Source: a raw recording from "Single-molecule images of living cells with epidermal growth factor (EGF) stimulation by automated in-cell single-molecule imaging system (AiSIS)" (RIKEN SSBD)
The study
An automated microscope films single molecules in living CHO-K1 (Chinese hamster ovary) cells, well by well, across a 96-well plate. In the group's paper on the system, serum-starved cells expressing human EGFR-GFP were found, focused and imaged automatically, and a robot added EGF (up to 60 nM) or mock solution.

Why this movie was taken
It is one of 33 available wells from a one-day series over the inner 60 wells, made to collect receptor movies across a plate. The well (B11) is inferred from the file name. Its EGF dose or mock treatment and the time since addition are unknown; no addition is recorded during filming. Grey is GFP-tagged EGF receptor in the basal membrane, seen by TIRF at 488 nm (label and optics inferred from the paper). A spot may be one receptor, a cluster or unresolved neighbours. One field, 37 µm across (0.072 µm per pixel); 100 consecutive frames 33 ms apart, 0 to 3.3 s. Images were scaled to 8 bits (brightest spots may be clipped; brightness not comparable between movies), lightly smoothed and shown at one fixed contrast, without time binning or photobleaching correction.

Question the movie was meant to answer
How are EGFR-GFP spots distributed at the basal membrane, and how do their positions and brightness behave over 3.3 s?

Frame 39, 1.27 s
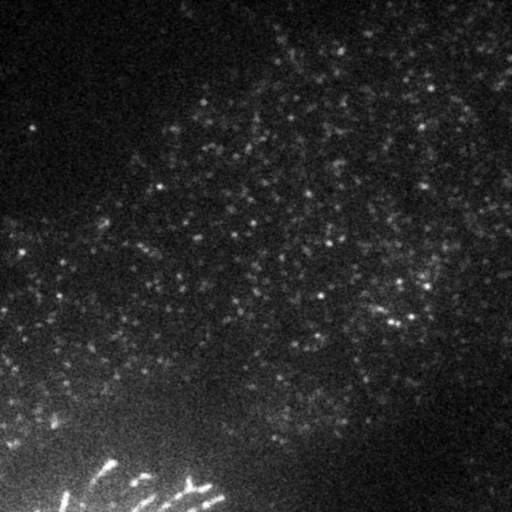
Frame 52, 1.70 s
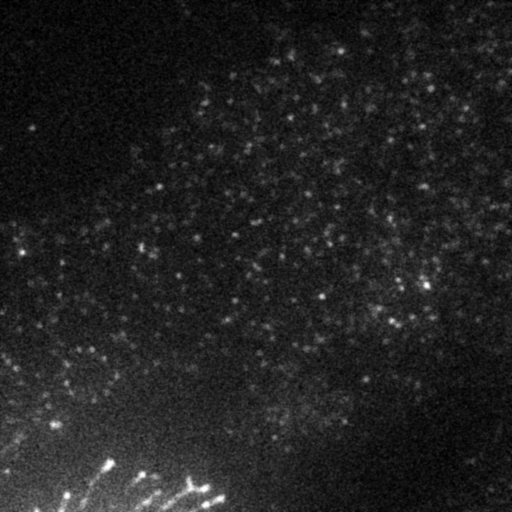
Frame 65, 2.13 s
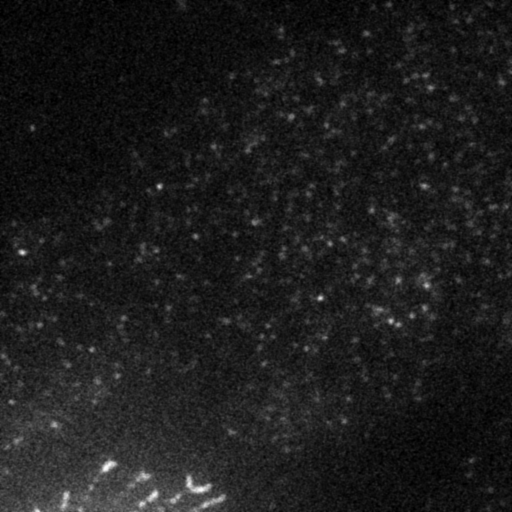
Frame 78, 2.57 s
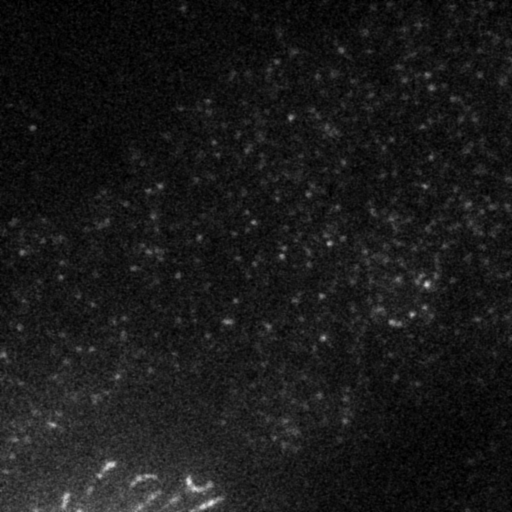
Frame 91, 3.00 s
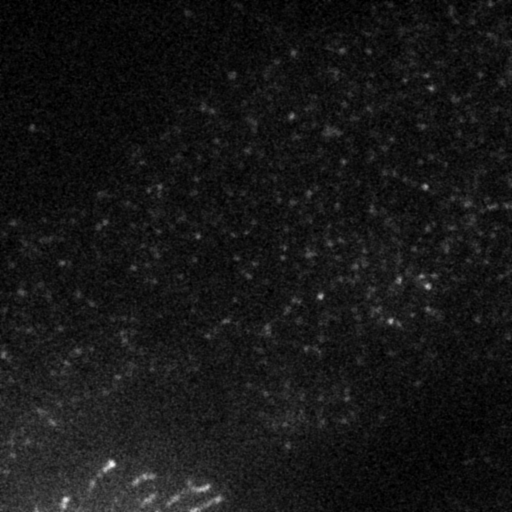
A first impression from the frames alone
One receptor assembly keeps most of its signal while other long-lived sites fade. Seen: the brightest assembly stays at one place and is still conspicuous at 3.30 s, while most other held sites and the cell as a whole fade. My notes put its contrast loss since 1.27 s at about a fifth, against more than half for most others. Inference: a trap that exchanges bleached for fresh receptors would do this, and would then be a dynamic capture site and not a fixed aggregate. A vesicle settling closer to the glass, early clipping that hid its losses, or chance selection of the one survivor could also do it.

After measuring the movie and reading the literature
A slow-fading receptor spot, probably chance bleaching
One bright receptor spot kept about three quarters of its light while most of the 19 similarly bright spots lost more than half, but with only a handful of glowing tags per spot, chance alone could readily leave one such survivor.

The missing test comes first: to show that a receptor trap refills, one would bleach a single assembly and watch it recover, with a marker for coated pits. That cannot be done here, and no other movie could be opened. Everything below rests on one site in one cell.

The slow fading is real. From 1.27 s to the end this EGFR-GFP site keeps 0.75 of its signal with a fixed aperture and 0.80 with one that follows it. It ranks first of 20 matched sites. The median of the 30 brightest is 0.34, and the whole cell keeps 0.48. Clipping does not account for this, as no pixel of the site is at 255 after frame 10, and the stage is steady.

It is not clearly different from the rest, however. Retention among the 20 runs from nearly zero to 0.68 apart from this site, which passes no outlier test at three brightness cuts. If each spot holds a handful of fluorophores, chance gives a broad spread. Random bleaching reproduces the observed spread best with about seven or eight units in this site, and then at least one of 20 sites would keep this much in 42-56% of cases. Over a wider range of unit sizes, 400 to 1250, the figure is 29-84%. A much smaller unit would make the survivor unlikely, but it predicts too narrow a spread. For a site named in advance the chance is only 1-7%; this one was picked after the fact.

Some measurements favour exchange. From frame 57 on the site barely fades, keeping 0.96, second of 35; three other sites do about as well. There is also a brief rise at frames 50-56, soon lost. No lasting gain is found, though gains below about 500 units would often be missed.

The site is less fixed than described. It begins as two touching spots, and its centre shifts over about 260 nm. Six of 20 sites, this one included, move as much or more, so this is ordinary. The likely source paper reports confinement of 264 nm and small clusters but, in the passages read, no single-site retention. Capture and escape of EGFR at coated pits is already in print, and low-mobility EGFR-eGFP in CHO cells recovers over minutes.

Verdict: a true, ordinary survivor. Chance bleaching is the likeliest cause, at about 70%; dynamic capture is neither shown nor excluded.

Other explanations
1) Unresolved composite, about 15%: neighbours merge and receptors wander inside an area about 0.3 um wide, partly within the aperture. Seen: two spots at frame 1 and position shifts; untested: that this raises retention. At frame 80 signal switches from y283.4 to y286.8 with the sum nearly unchanged, which suits one moving cluster or a swap. 2) Trap exchanging bleached for fresh receptors, about 10%: for it, the flat 0.96 retention from frame 57 (rank 2 of 35), the low chance for a site named in advance, and a short rise of about 490 units at frames 50-56. Against: no lasting gain, three other sites are equally flat, and no outlier. The decisive test, bleaching one assembly and watching recovery with a pit marker, cannot be run here. 3) Vesicle or membrane settling towards the glass, about 5%: no lasting rise, but height is not measured. 4) Clipping of early frames: no target pixel at 255 after frame 10, so it does not explain the stated interval; clipping before this decoded copy cannot be checked. 5) Drift or repeated frames: rejected.

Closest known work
Nearest: PMC4648588 (opened, passages): EGFR alternates between free, confined and immobile states, immobile lifetime about one second, aggregates in clathrin-coated pits and escapes; this is the proposed capture site. Differs: other labels, pits identified; here no marker and no exchange shown. Nothing new remains beyond one well-retained site. PMC6076334 (opened, passages): same label and microscope, small oligomers, 264 nm confinement; no single-site retention in passages read. PMC6650801 (opened, passages): EGFR-eGFP in CHO; low-mobility bleached receptors recover over 150-200 s under intermittent light, far longer than this movie. PMC9131850 (opened, passages): EGFR-GFP foci bleach in several stochastic steps, two to tens of molecules; SW620 cells. PMC9302895 (not opened): counting molecules by bleaching steps.

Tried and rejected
Apertures fixed, following and wide: retention unchanged over the stated interval. Bright-group membership as the cause: weighted retention 0.41 in the group (n 8) against 0.30 elsewhere (n 60), p 0.25; small n. Free-width Gaussian flux was unstable because of neighbours and was not used. Withdrawn from my first report: that the best of 20 is expected to keep 0.80-0.96, as the units used over-predict the spread; that the site holds four to six units, now about 7-8 and uncertain; and that its movement stands out, which came from comparing it with three chosen steady sites. Molecule numbers depend on step penalty, so none is claimed exactly. Could processing make it? Smoothing and fixed contrast do not favour one site; the excerpt is all 100 frames. Picking sites bright at frames 35-43 and then naming the best does favour a high value, and merging neighbours within the aperture may add signal.

